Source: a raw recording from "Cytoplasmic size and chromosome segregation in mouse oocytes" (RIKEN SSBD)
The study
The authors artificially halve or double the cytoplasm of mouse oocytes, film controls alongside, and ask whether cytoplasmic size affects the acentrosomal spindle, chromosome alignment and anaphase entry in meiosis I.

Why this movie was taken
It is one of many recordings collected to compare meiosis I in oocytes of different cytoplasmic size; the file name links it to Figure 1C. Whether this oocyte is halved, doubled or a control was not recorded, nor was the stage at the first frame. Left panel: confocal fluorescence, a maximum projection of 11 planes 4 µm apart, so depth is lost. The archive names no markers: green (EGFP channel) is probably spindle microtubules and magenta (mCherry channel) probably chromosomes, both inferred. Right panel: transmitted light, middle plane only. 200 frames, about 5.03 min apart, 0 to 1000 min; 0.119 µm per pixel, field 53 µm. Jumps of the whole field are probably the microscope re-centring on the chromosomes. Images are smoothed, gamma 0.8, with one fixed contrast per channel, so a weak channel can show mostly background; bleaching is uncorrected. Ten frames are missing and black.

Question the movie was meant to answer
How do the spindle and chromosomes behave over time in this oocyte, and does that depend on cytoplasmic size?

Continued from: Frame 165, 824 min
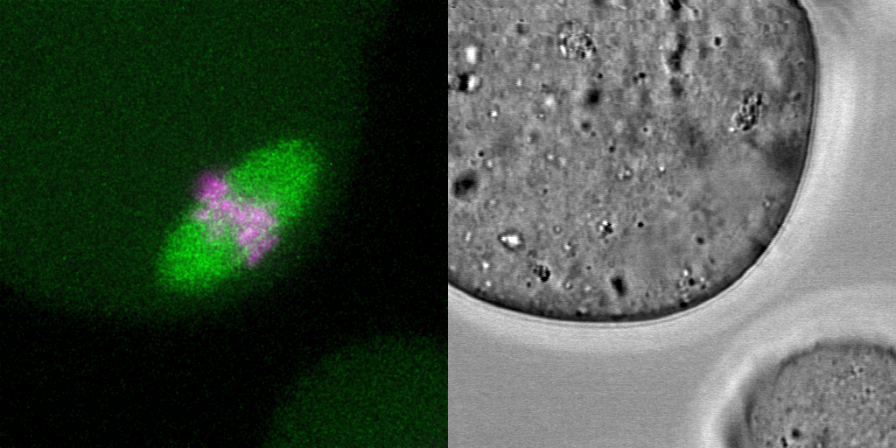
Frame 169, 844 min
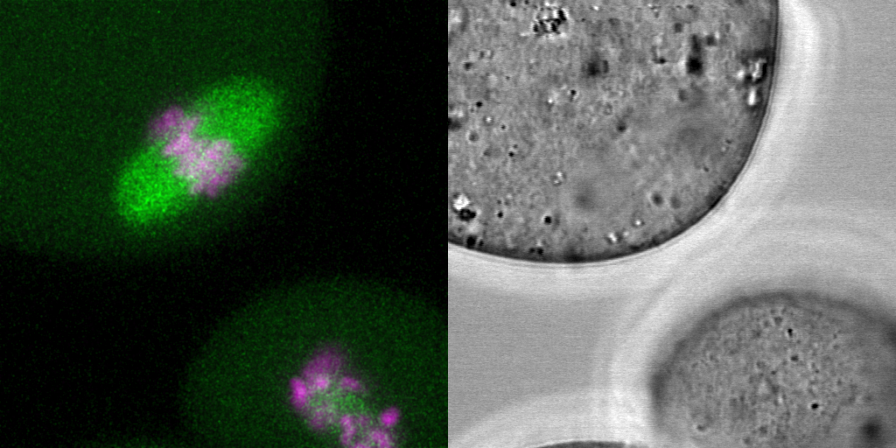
The oocyte is still holding what is probably metaphase II: its spindle stays bipolar, about 23–24 µm long and roughly 10 µm inside the nearest cortex, with no sister separation. Its chromosomes keep shifting within the band. Near the cortical end they spread along the spindle axis at 834–839 min, leaving a gap between clumps, then closed up by 844 min. This reversal argues against anaphase onset and fits unsteady attachments, though tilt could contribute. The protruding group remains but now looks more continuous with the band.

The neighbouring cell contains condensed chromosome clumps, visible from 829 min and by 844 min spread over at least 15 µm around weak microtubule signal. It shows no clear bipolar spindle or nucleus, so it remains M-phase-like. This matches the polar body's earlier course, but the cell appears over 30 µm wide, against the earlier 26 µm, so it may be flattened or another cell. It shifted about 7 µm relative to the oocyte; no bridge is detectable.

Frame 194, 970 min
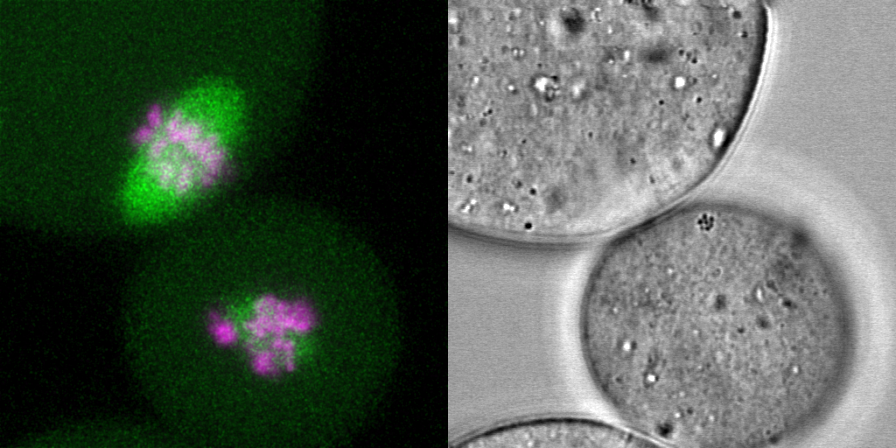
The oocyte is still holding metaphase II, and the arrest interpretation is now stronger: its spindle has stayed bipolar for nearly six hours, and its equatorial band has lasted about five hours, against roughly three for the meiosis I plate, without sister separation. By 884 min the band was compact and side-on, across a spindle about 24 µm long. At 950 min separate chromosomes, presumably dyads, filled a disc about 12 µm across, as expected looking down the spindle axis. Tilt therefore probably explains much of the looseness I earlier linked to unsteady attachments, including the spread now. One small group still projects beyond the microtubules.

The spindle remains within about 8–10 µm of the cortex, without clear migration. The neighbouring cell touched the oocyte by 905 min. Its outline varied from a 34 by 24 µm oval to a circle about 29–32 µm across, so deformation may partly explain its size, but its identity as polar body stays unproven. Its chromosomes shift around weak microtubules without forming a bipolar spindle; limited cytoplasm could be a cause, though this is untested.

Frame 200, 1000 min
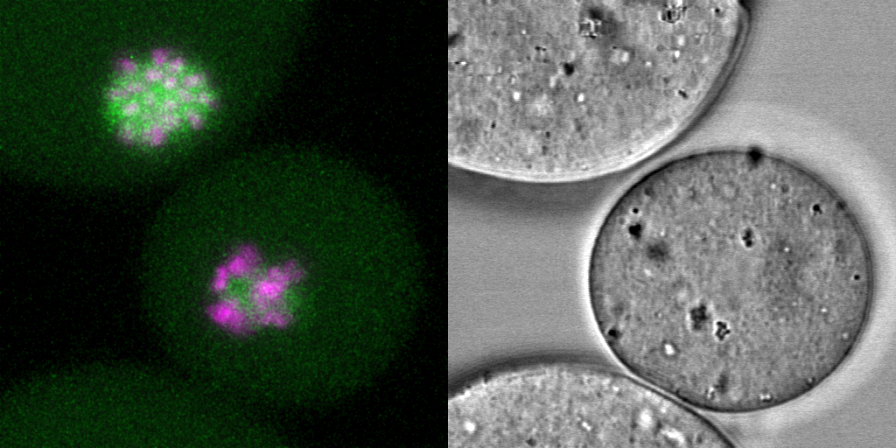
The oocyte ends the recording still in metaphase II, about 6.4 hours after its bipolar spindle appeared and without visible sister separation, as expected if Emi2 restrains APC/C. Its spindle kept its organization but turned: the projected length fell from about 21 to 13 µm, mostly between 975 and 990 min, as separate chromosomes, presumably dyads, spread evenly over a 12–13 µm disc. This fits a view along the spindle axis better than collapse, since a similar tilt reversed between 950 and 970 min. The projecting group now sits among the rim chromosomes, so it was probably peripheral on the plate, not uncaptured. Axial misalignment would be hidden here.

The plate remains about 10 µm from the nearest visible cortex. The neighbouring cell, round and 31–33 µm wide, still cycles its chromosomes around weak microtubules without two poles; its size further weakens its identification as the polar body. One oocyte of unrecorded treatment cannot show a size dependence.

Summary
This mouse oocyte completed meiosis I and entered meiosis II, probably assembling each spindle around its chromosomes without centrosomes. Marker identities are inferred. Its nuclear border and nucleolus had disappeared from view by 5 min, and microtubules gathered among the condensing bivalents by 30–35 min. A microtubule ball became a bipolar spindle by about 181–196 min. The bivalents then congressed unsteadily: one left the band and lay close to a pole at 241–246 min. None was visibly off the equator by 271 min, and a tight plate formed by 291 min.

The plate held until 447 min, while the spindle became longer and slimmer and drew slowly nearer the cortex. Homologues had separated by 452 min, about 7.5 hours after envelope breakdown, probably once checkpoint inhibition of APC/C was relieved. The oocyte extruded a large polar body, then lost its detectable midzone by 543 min without visibly forming a nucleus. Retained chromosomes dispersed, and a second microtubule ball formed by 568 min. A bipolar spindle was evident by 613 min, its chromosome band looked settled from about 769 min, and it persisted to 1000 min without visible sister separation, consistent with Emi2-mediated metaphase II arrest.

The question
The movie answers the question partly. It shows the sequence in this oocyte: bipolarity about three hours after envelope breakdown (181–196 min), complete visible alignment by 271–291 min, and separated homologues at 452 min. No chromosome was left in the midzone from 457 min, although projection prevents reliable counting. The meiosis I spindle was longest, near 30 µm, as it became bipolar, then about 23–28 µm at metaphase; the meiosis II spindle measured about 23–25 µm when side-on.

It does not answer the size question. The treatment is unrecorded and there is no control. A diameter near 56 µm is what halving a 70 µm oocyte would give and so favours a halved oocyte, but this is inference. Testing size dependence needs identified halved, control and doubled oocytes, with three-dimensional measurements.

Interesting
First, meiosis I produced a polar body about 26–27 µm wide, a little under half the oocyte's diameter. One study reports a ratio of 41–43% in controls and calls only those above 50% large (PMC7341875), so asymmetry here is at most modestly weakened. The spindle began anaphase parallel to the cortex and about 10 µm inside it, which could contribute. Size is fairly certain, cause is not. Test by tracking spindles, furrow and actin before and after anaphase onset in size-matched oocytes while perturbing formin-2.

Second, the polar body's chromosomes dispersed within microtubule signal at 563–568 min without a visible nucleus. Its large cytoplasm may sustain M phase; I am moderately confident of the state, not its cause. A neighbour of unproven identity also lacked two poles through 1000 min. Test with a Cdk1 sensor and lineage-tracked fragments of graded volume.

Third, the oocyte's chromosomes began loosening by 513 min while midzone microtubules, already fading, remained until about 538 min. Meiosis II may therefore begin before meiosis I's spindle is dismantled. I am moderately confident of this overlap. Test by imaging cyclin B1, PRC1 and kinetochores together.

